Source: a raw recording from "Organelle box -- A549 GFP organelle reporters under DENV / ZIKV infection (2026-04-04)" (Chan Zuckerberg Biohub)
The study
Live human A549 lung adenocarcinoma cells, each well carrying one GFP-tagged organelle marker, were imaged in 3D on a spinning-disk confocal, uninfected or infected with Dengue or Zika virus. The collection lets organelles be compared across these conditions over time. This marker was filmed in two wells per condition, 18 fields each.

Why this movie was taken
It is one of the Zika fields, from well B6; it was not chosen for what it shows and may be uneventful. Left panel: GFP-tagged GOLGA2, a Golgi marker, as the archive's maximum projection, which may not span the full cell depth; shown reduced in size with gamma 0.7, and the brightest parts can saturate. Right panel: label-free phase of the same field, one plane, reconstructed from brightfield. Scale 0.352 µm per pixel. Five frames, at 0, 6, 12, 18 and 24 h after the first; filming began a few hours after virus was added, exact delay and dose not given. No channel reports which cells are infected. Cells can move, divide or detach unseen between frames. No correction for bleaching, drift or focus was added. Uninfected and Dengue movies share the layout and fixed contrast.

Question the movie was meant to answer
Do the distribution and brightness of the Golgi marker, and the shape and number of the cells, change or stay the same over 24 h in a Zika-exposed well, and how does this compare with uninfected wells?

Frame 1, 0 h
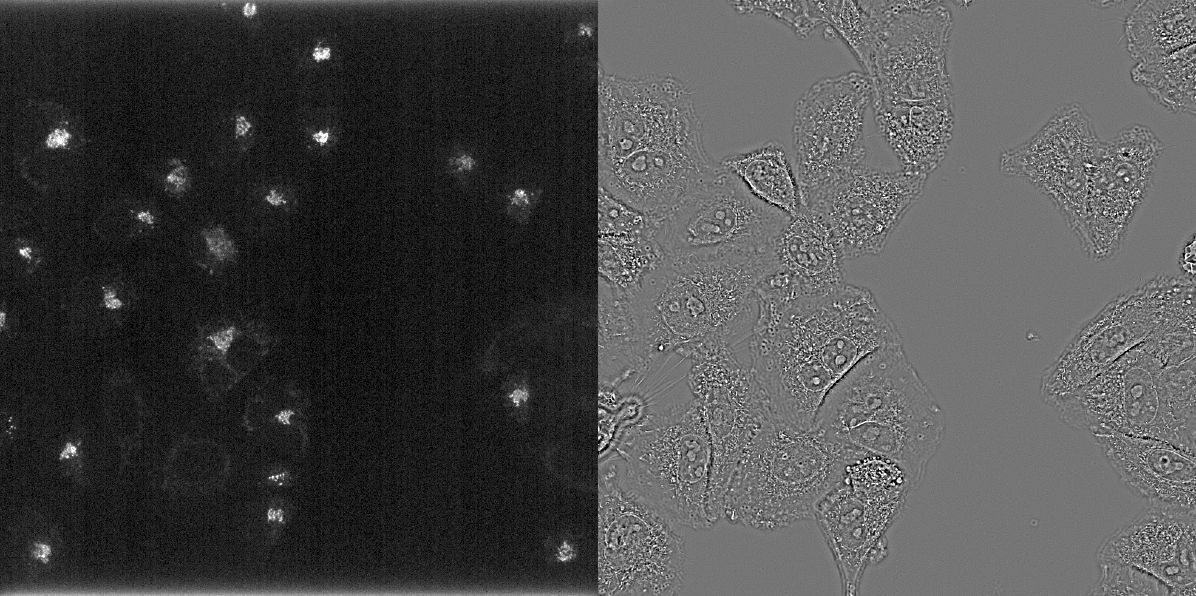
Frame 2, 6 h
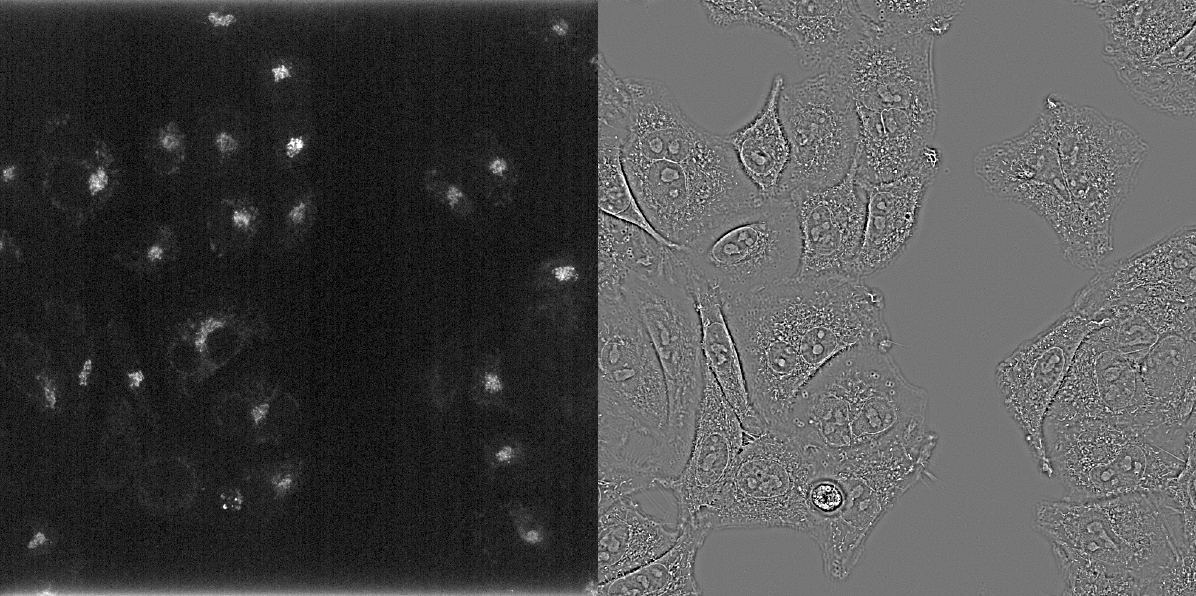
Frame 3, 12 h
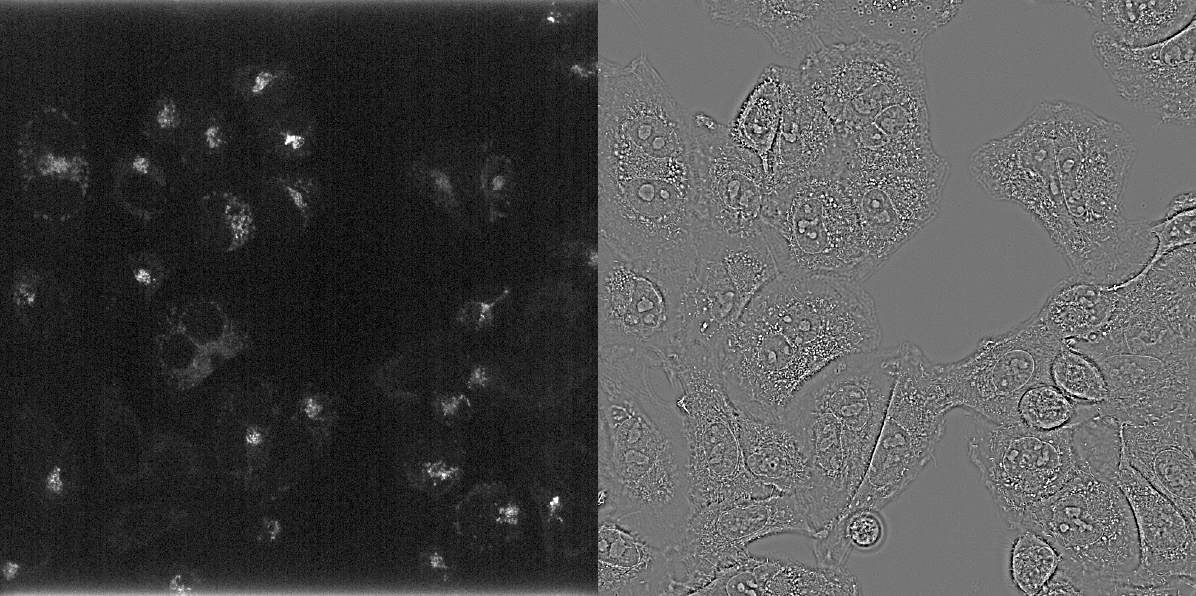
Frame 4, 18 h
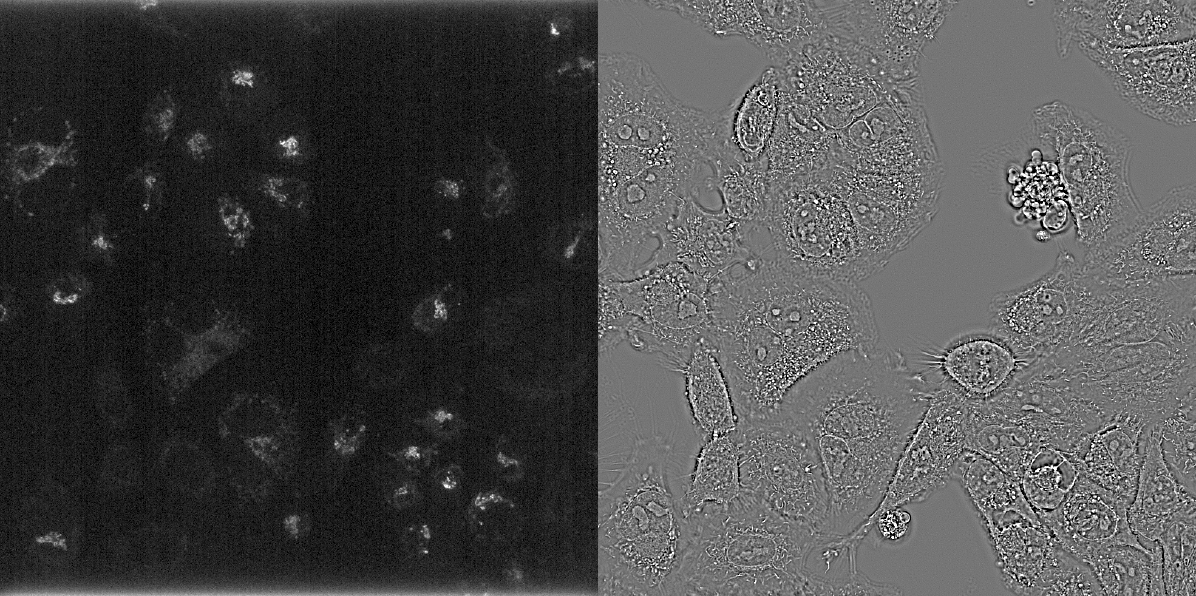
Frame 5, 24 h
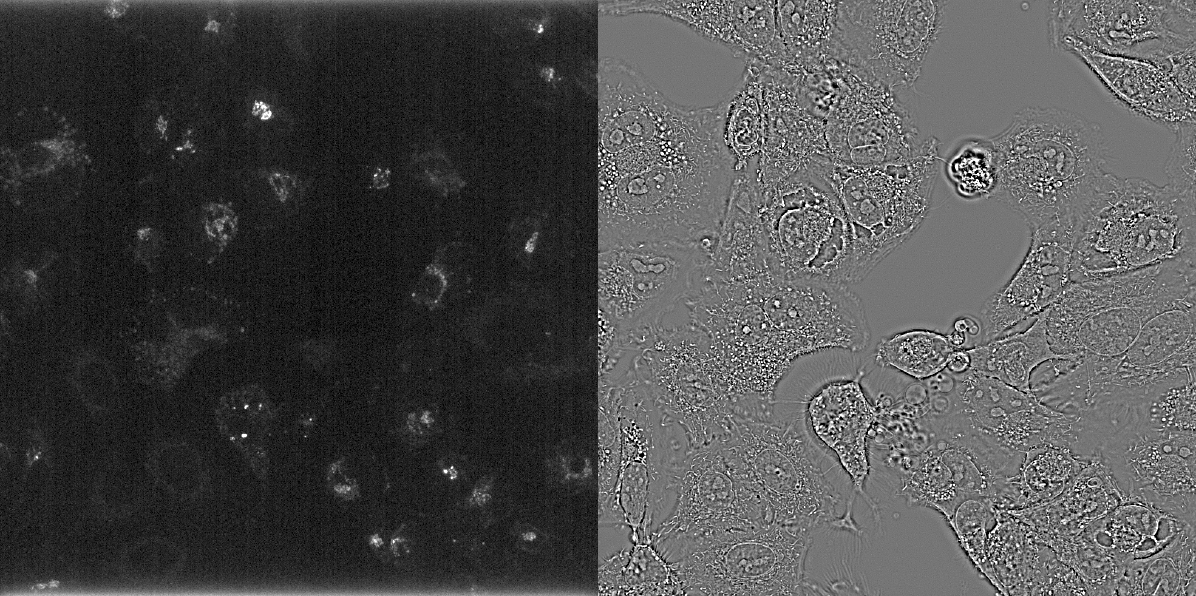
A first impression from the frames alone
A living cell turns its Golgi band into a near-featureless GOLGA2 haze. GOLGA2 forms a curved band against one nucleus at 6 h. By 12 h it is a dim haze outlining both nuclei, and at 18 and 24 h it is a diffuse patch with faint scattered puncta. The cell stays flat and attached, and nearby Golgis remain crisp. Earlier measurement found the peak falling far more than total signal from 6 to 12 h, so redistribution outweighs loss at first. The haze lacks the discrete mini-stacks expected from simple ribbon scattering. Very small vesicles, absorption of Golgi into ER, or release of GOLGA2 from membranes are all possible. Zika as the cause is a guess, because infection is unmarked.

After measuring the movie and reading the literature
A cell's Golgi spreads into a haze
In one flat, attached, two-nucleus cell of a Zika-exposed well, the bright compact Golgi gave way between 6 and 12 hours to a dim, grainy patch on the other side of the nuclei that stayed until 24 hours; whether the virus caused it is untested, and fixed-cell studies of Zika already describe a similar end state.

First, the limits. One cell shows the whole change. No stain reports infection, no ER marker or z-stack is available, Dengue was not opened, and 0 of 2 other Zika movies repeat it. The cause is therefore untested.

What is seen is solid. At 0 and 6 h a flat two-nucleus cell carries a compact GOLGA2 body beside its nuclei, with weak haze around them. At 12 h the body is gone and a dim patch fills cytoplasm on the other side of the nuclei, remaining at 18 and 24 h. Nuclei, nucleoli and attachment persist.

Between 6 and 12 h the peak falls 58% (547 to 228), while total light falls only 1% with gap background or about 8% with the higher field background (arithmetic). Spreading therefore outweighs loss in that step. By 24 h the two backgrounds give 2% and 22% loss, so conservation to the end is not established. The maximum projection is not additive and may miss depth; it could distort the budget, though neighbouring Golgis keep their peaks at 12 h.

The patch is not featureless. Its grain exceeds a smooth noisy pool and is closest to 240-480 equal simulated sources (one frame). That disfavours purely cytosolic GOLGA2 but does not separate small vesicles from textured ER.

The marker's centre crosses the nuclear pair, and the patch then overlaps a coarse phase zone (correlation 0.35 to 0.84). This was not measured in controls, spreading alone would raise it, and a large uninfected cell also has a granular zone. It is suggestive only.

For a viral link: 0 of 3 hand-picked large uninfected cells lose their bright body, and a haze-only detector finds 0 objects in 15 uninfected frames. Against: no repeat in 2 other Zika movies; in the main field one further cell is partial and one uncertain, and both lose light (363 to 261; 141 to 91). General stress remains a serious rival.

The literature makes the end state expected. The nearest paper opened, PMC8699624, reports GM130 dispersed on a viroplasm beside the nucleus in Zika-infected cells at 24 h. Fuzzy GM-130 is known at 48 h, EM finds canonical Golgi absent with fusion into ER suggested, and cites a contrary Vero study. The record has no results. What remains new is a live before-and-after view of one cell. I rate it a new case of a known kind, with Zika-associated dispersal at about 45%.

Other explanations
1. Stress, pre-death change or giant-cell variation without viral cause: about 20%. For: a nearby cell dies, whole-field phase texture rises 14.9 -> 30.1, not seen in 2 other Zika movies. Against: 0 of 3 large uninfected cells do it, a small sample.
2. Golgi absorbed into ER: about 15%. For: haze outlines both nuclei at 12 h; fusion proposed in PMC8435300. Cannot be separated without ER and transmembrane Golgi markers; a textured ER could also give the grain.
3. GOLGA2 released to cytosol: about 10%. Against: patch confined to one zone and grainier than a smooth pool. A cytosolic fraction is not excluded.
4. Projection, defocus or autofluorescence: about 8%. The maximum projection may miss depth and is not additive, so a Golgi moved out of the slab could contribute; sharp neighbours at 12 h and the haze gain at the same time argue against it as the whole account. Pre-existing hazy cells without Golgi (other2) show a non-Golgi haze exists.
5. Mitosis or mistaken cell identity across the 6 h gap: about 2%. An uninfected mitotic cell rounds, shows bright dots and has a ribbon 6 h later (other7); the focal cell keeps its outline, two nuclei and nucleoli.

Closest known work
Nearest: PMC8699624 (opened in passages). Zika in SNB19 cells at 24 h p.i.: GM130 Golgi becomes a more dispersed structure on the surface and/or at the core of a juxtanuclear viroplasm, in 100% of cells with a mature one. Same: marker, virus, dispersal beside the nucleus. Differs: fixed, infection stained, other cell line. The caption of Fig. 3g' suggests the same state; figure not viewed. Left as new: a before-and-after record of one live cell, with a rough light budget; the viroplasm itself is not shown here.
PMC8648732 (opened): fuzzy GM-130 throughout the cytoplasm in Zika/Dengue cells at 48 hpi, as with monensin; fixed, later, not confined to one zone.
PMC8435300 (opened): EM, canonical Golgi absent or withered in Zika glioblastoma cells, fusion with ER suggested; it notes a contrary report of a well-defined Golgi in Vero E6. It cites Cortese 2017 for altered GM130; Cortese not found or opened (the id guessed at a check was an unrelated paper).
PMC10754076 (opened): live ER imaging of perinuclear replication compartments, 50-300 µm²; ER marker, not Golgi.
PMC10766649 (opened): no Golgi passage. PMC7925091 (HCV Golgi fragmentation): abstract only.

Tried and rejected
Rejected: saturation and field-wide focus loss or bleaching as the cause at 12 h; smooth-haze null; mitosis.
Not counted as repeats: other2 giant cell hazy from 0 h and an edge Golgi; two large other3 cells ending near a dead rounded cell and a reduced compact Golgi.
Withdrawn from my first draft: full conservation of light to 24 h (depends on background and polygon); three cells going the same way (1 clear, 1 partial, 1 uncertain); phase overlap as evidence for a viral compartment (no control measured, and an uninfected cell also has a granular zone).
Control tracks are imperfect: other7 frame 2 is mitotic, and other10 frame 2 has a low total, probably because the fixed circle misses part of the cell. The haze-only detector drops any component containing a bright pixel, so it favours dim fields.
Not run: Dengue movies, other uninfected cells' polarity and phase correlation, blind choice of cells.

